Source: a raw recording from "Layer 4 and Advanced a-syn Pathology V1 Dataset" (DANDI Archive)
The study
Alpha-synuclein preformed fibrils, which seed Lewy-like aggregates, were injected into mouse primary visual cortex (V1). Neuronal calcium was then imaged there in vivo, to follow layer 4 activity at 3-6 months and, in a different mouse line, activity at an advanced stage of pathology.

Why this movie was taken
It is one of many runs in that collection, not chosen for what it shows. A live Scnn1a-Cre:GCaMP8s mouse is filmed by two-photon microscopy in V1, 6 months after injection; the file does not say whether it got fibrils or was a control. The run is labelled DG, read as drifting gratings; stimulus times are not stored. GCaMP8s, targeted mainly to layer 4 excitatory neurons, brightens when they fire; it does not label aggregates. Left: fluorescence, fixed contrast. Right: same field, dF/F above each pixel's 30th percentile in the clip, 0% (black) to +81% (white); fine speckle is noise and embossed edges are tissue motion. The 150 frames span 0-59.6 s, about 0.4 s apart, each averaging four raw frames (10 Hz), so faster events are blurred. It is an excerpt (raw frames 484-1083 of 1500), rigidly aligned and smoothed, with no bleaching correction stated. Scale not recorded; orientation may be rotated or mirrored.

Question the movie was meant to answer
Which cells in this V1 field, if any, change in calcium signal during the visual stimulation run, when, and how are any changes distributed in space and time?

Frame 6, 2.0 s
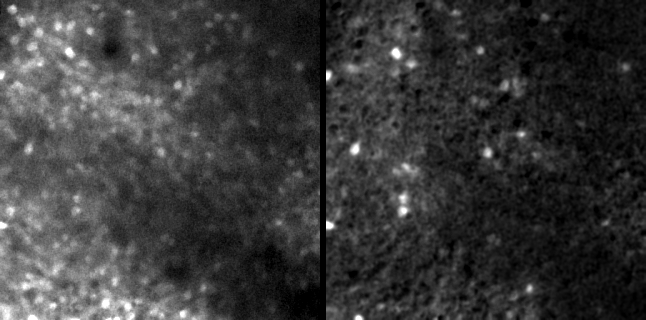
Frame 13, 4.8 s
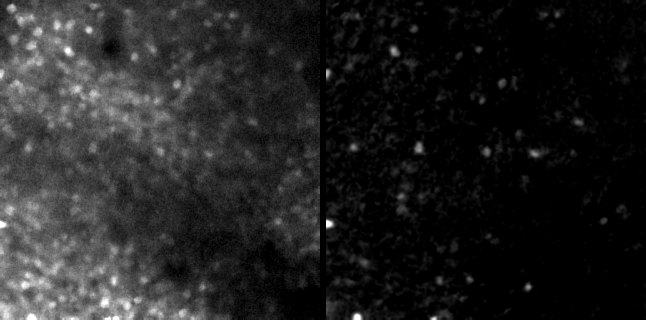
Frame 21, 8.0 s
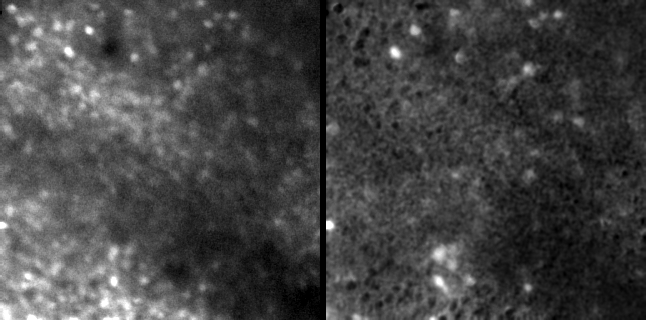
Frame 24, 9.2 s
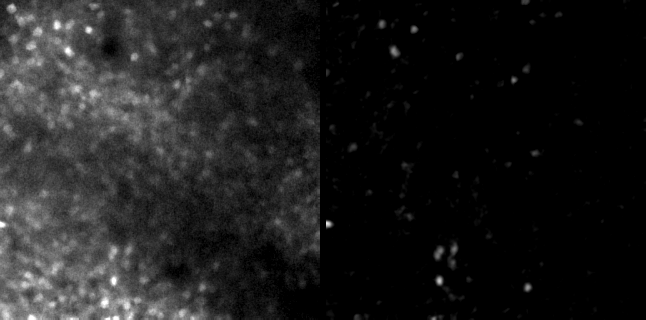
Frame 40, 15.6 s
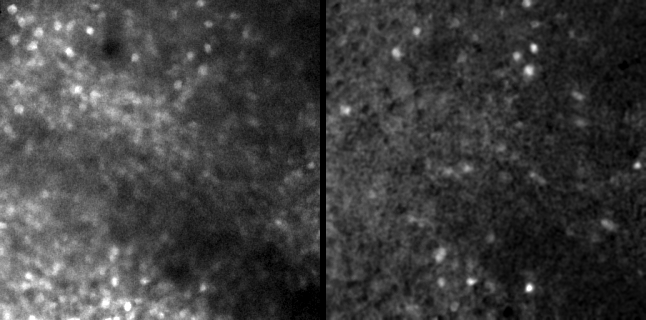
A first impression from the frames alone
A multi-part set active at about 2-3 s seems to reappear at about 31-33 s. Seen: the between-patch soma, the small group near it and the upper-patch margin cluster are raised together at 2.0-3.2 s and again at 31.6-32.8 s, at matching positions by eye. Other members differ, since the strong upper-patch cell of the first episode is absent from the second. The separate soma also fires alone with other partners near 42.4 s. Inference: a partial repeat of a spatially distributed pattern about 30 s apart could mean that the same grating direction returned, or that an intrinsic assembly replayed. The summary emphasises turnover, and this repeat cuts against pure turnover.

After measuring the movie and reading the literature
Same visual-cortex cells partly fire together again
In a one-minute recording of mouse visual cortex, about 11 of 31 cells that brightened together at 2 seconds did so again at about 31 seconds, and a stronger match came at about 42 seconds, which could be an ordinary response to a similar picture being shown again, although the picture times were not recorded.

A scattered set of layer 4 neurons switched on together at 2.0 s, and the first reader saw part of it return at about 31 s. The return is there but partial, and it is not the best repeat in the clip. What decides its cause, the stimulus times, is not stored.

I inverted the display gamma of the fluorescence panel, subtracted local background, took 268 cell-sized regions and compared rises at each onset, because calcium signals decay slowly. With onsets aligned within two frames, 11 cells are shared between the 2.0 s and 31 s onsets (31 active in each), where 5.6 are expected if each cell and each beat keeps its own activity level (p = 0.005). Without that alignment the overlap is 4 cells and not significant (p = 0.09), and the match is unremarkable against the best of all lags (p = 0.12-0.57). The isolated soma, a cell at the upper patch's margin and one or two of the small group are the same pixels. The rest is turnover: the group's bright pair is replaced by another, and the cells on the right swap.

Two statements need correcting. At about 42 s the soma does not fire with other partners: that onset is the strongest match to 2.0 s, with 15 shared cells of 31 and 18, 3.4 expected (p = 0.0025). And the bright upper-patch cell does rise at 31 s, to a lower level. An onset near 50 s is only marginal.

The likeliest cause is ordinary: a similar grating returning. Activity carries a 4.0 s beat, which I infer is the grating cycle, and the 42 s repeat comes about 10 beats after the first. But the 31 s onset falls at about 7.35 beats, so the pair the reader chose supports this least, and successive beats at 14-22 s resemble each other, as slow brain state would also give. An intrinsic assembly stays possible.

With the same strict null, recurrence is robust in one of five other movies (the same mouse at the same age), alignment-dependent in one and absent in three, so I claim it for this clip and that run only. The specific cells could not be followed, as fields do not register. Motion, light leak, frame averaging and excerpting are poor explanations for a spatial pattern returning 30-40 s later, though axial movement is untested.

Recurring co-active groups with partial membership are described in layer 2/3 of visual cortex (PMC8376248), and most cells at layer 4 depth respond to gratings (PMC7092962). What remains new is one more instance. No source paper was found, and nothing can be attributed to alpha-synuclein.

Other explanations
1. Intrinsic assembly or arousal/locomotion-linked reactivation as main cause: about 25%. For: off-beat 31 s onset, slow multi-beat blocks. Against: the best match lies on a whole beat. Not testable without stimulus and running records.

2. Chance overlap of frequently active cells: about 1% for the 42 s match (p = 0.001-0.0025); about 10% for the 31 s match taken alone (p = 0.005 aligned, 0.09 unaligned, 0.12-0.57 against all lags).

3. Motion, focus or neuropil: about 4%. Against: shifts at most 0.5 px, global signal uncorrelated with shift; 31 ROIs rise and 5 fall at frame 6, 31 and 4 at frame 78; neighbours about 13 px apart behave differently. For: at frame 105, 18 rise and 6 fall; at frame 126, 21 rise and 11 fall; bright ROIs show embossed edges at frame 6. Axial movement untested.

4. Neighbouring but different cells: true for part of the small group and the right-hand cells, false for (28,148), (177,85), (80,166) and (69,52).

5. Light leak: very unlikely. The 4 s amplitude scales with tissue brightness, 6 to 33 units.

6. Processing of the file: averaging four raw frames blurs timing and may merge cells firing up to 0.4 s apart. A single plane with out-of-focus light can mix overlapping cells. Neither copies a pattern to a time 30-40 s later. The 30th-percentile baseline cancels in rise measures. The excerpt limits the number of repeats, so rates should not be generalised.

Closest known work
Nearest, PMC8376248 (passages opened): in mouse visual cortex layer 2/3, groups of co-active cells are detected by frame-to-frame Jaccard similarity and recur within sessions and over weeks, spontaneously and with gratings. Same: recurring population vectors with partial membership. Differs: layer 2/3, one grating orientation, stimulus times known, no fibrils. Left as new: only one more instance, in a layer 4 line of unknown injection status.

PMC7092962 (passages opened): about 90% of V1 neurons at layer 4 depth respond to drifting gratings, with measured orientation and direction selectivity, which predicts overlap when a grating returns. Differs: trial-averaged tuning, 13 s blanks, no fibrils.

PMC8397766 (passages opened): reliable and stable V1 grating responses with trial-to-trial variability. Differs: not restricted to layer 4, no fibrils.

PMC8643497 (not opened; abstract opening seen in search): in vivo cortical circuit dysfunction after striatal alpha-synuclein seeding; disease context only.

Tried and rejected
- Raw similarity matrix: dominated by slow decay and multi-beat blocks, so rises were compared instead.
- Beat permutation without beat totals: too lenient. The strict null cut the other movies from 4 of 5 to 1 of 5 robust.
- Expected overlaps of 3.0-3.6 for the 31 s pair: too low; the strict null gives 5.6.
- 50 s as a good repeat: r = 0.48 (p = 0.002 against all lags), but overlap p is 0.05 and 11 ROIs fall, so held as marginal.
- Registering the other mouse 1965 fields: failed.
- A fixed presentation order from the lag profile: small peaks at 20, 40, 48 and 51.6 s, no clean cycle.
- Onsets at frames 62, 70 and 111 have many falling ROIs (16-40) and were not interpreted.
- Not possible: all 1500 raw frames.

